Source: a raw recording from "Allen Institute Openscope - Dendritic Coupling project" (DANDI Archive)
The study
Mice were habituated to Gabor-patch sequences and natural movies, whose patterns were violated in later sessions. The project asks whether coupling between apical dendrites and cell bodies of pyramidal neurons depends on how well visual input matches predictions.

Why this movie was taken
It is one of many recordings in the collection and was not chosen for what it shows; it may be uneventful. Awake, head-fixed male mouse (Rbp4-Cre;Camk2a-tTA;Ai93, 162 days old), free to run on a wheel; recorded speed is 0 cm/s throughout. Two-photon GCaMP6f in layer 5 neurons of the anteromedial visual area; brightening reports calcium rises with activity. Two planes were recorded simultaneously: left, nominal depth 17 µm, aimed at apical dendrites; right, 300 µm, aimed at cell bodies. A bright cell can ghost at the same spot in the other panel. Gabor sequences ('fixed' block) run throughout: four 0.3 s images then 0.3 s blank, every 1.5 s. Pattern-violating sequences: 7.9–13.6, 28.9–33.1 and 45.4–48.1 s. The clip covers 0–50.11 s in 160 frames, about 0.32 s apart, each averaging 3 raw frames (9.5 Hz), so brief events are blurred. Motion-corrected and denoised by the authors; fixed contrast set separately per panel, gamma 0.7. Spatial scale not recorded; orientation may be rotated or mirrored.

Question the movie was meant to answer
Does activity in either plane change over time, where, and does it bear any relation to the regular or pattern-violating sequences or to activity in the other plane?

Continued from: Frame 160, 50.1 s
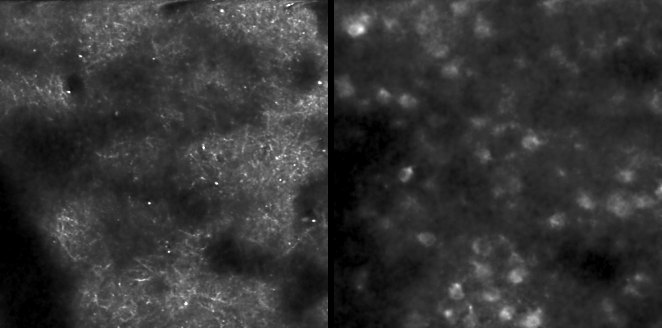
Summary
Layer 5 pyramidal neurons receive input at their cell bodies and, through apical dendrites, at tufts near the cortical surface. GCaMP6f reports calcium entering both, from somatic spiking or from dendritic and back-propagating spikes. Throughout the movie, individual somata filled with calcium and cleared it, mostly within one to two seconds and mostly out of step with their neighbours. The liveliest stretch was 21.7–25.5 s, during regular sequences: two neighbouring cells flared, a scattered group rose by 24.0 s, a mid-field soma flared by 24.6 s, and a lower-edge soma became the brightest by 24.9 s. The diffuse signal between cells peaked then in both planes. Another scattered group appeared at about 36 s, the lower-edge soma stayed loaded at about 37.5–39.4 s, a side-edge soma and three tuft branches flared together at 44.1 s, and two distant cells peaked at 48.8 s before decaying to 50.1 s. In the tuft plane, short branches and rows of puncta lit briefly, notably at 6.0–6.3 s, 18.9 s and in a bent process at 24.3 s.

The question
Partly answered. Activity clearly changes in both planes, in scattered somata and short tuft branches. It shows no consistent relation to the violations: cells were active within all three, but detected somatic rises were no more frequent then (about 1.1 against 1.6 per second, within chance), and the largest responses came during regular sequences. Rises were not concentrated at any phase of the 1.5 s sequence; frame averaging prevents a test against each 0.3 s image, and three violations are too few to exclude a mismatch effect. The planes are related. Their diffuse signals rise and fall together (correlation 0.74), as they also do in two other recordings of this mouse, one without violations, so no violation is needed; neuropil activity, optical leakage or slight axial motion could contribute. Nine of 25 somata tested have a tuft site, at a different position, that follows them more closely than expected by chance, including pairs at 16.4, 23.3, 37.8 and 44.1 s. Many other bursts had no match, which fits reports that nearly all tuft events also appear in the soma whereas many somatic events fade before the tuft (PMC6974354), or tufts outside the plane. No branch is traced, so how coupling depends on prediction cannot be judged.

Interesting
1. One short tuft process lit up only with the ring-shaped mid-field soma's two bursts, at 21.7–22.1 and 48.5–48.8 s, the first in regular sequences and the second just after a violation. They are probably one neuron; confidence is moderate, since two events could reflect shared input. Test by tracing the branch in a structural stack and following the pair through the whole session.

2. A network-wide rise at 23.3–24.9 s accompanied the scattered bursts, and part of that set, a small cell near the dark margin and upper-edge tissue, brightened again at about 36 s. This could be an arousal fluctuation in a still mouse or a recurring ensemble. Confidence is low, because leakage between planes or slow focus drift may contribute. Test with pupil size, axial-motion correction and shuffled controls.

3. A lower-edge neuron, in the same place each time, responded for seconds around 25 and 37–39 s but briefly at 48.8 s. It may switch between sustained and brief firing. The long responses are clear; their spiking basis is less certain. Test with targeted electrical recording and longer imaging.

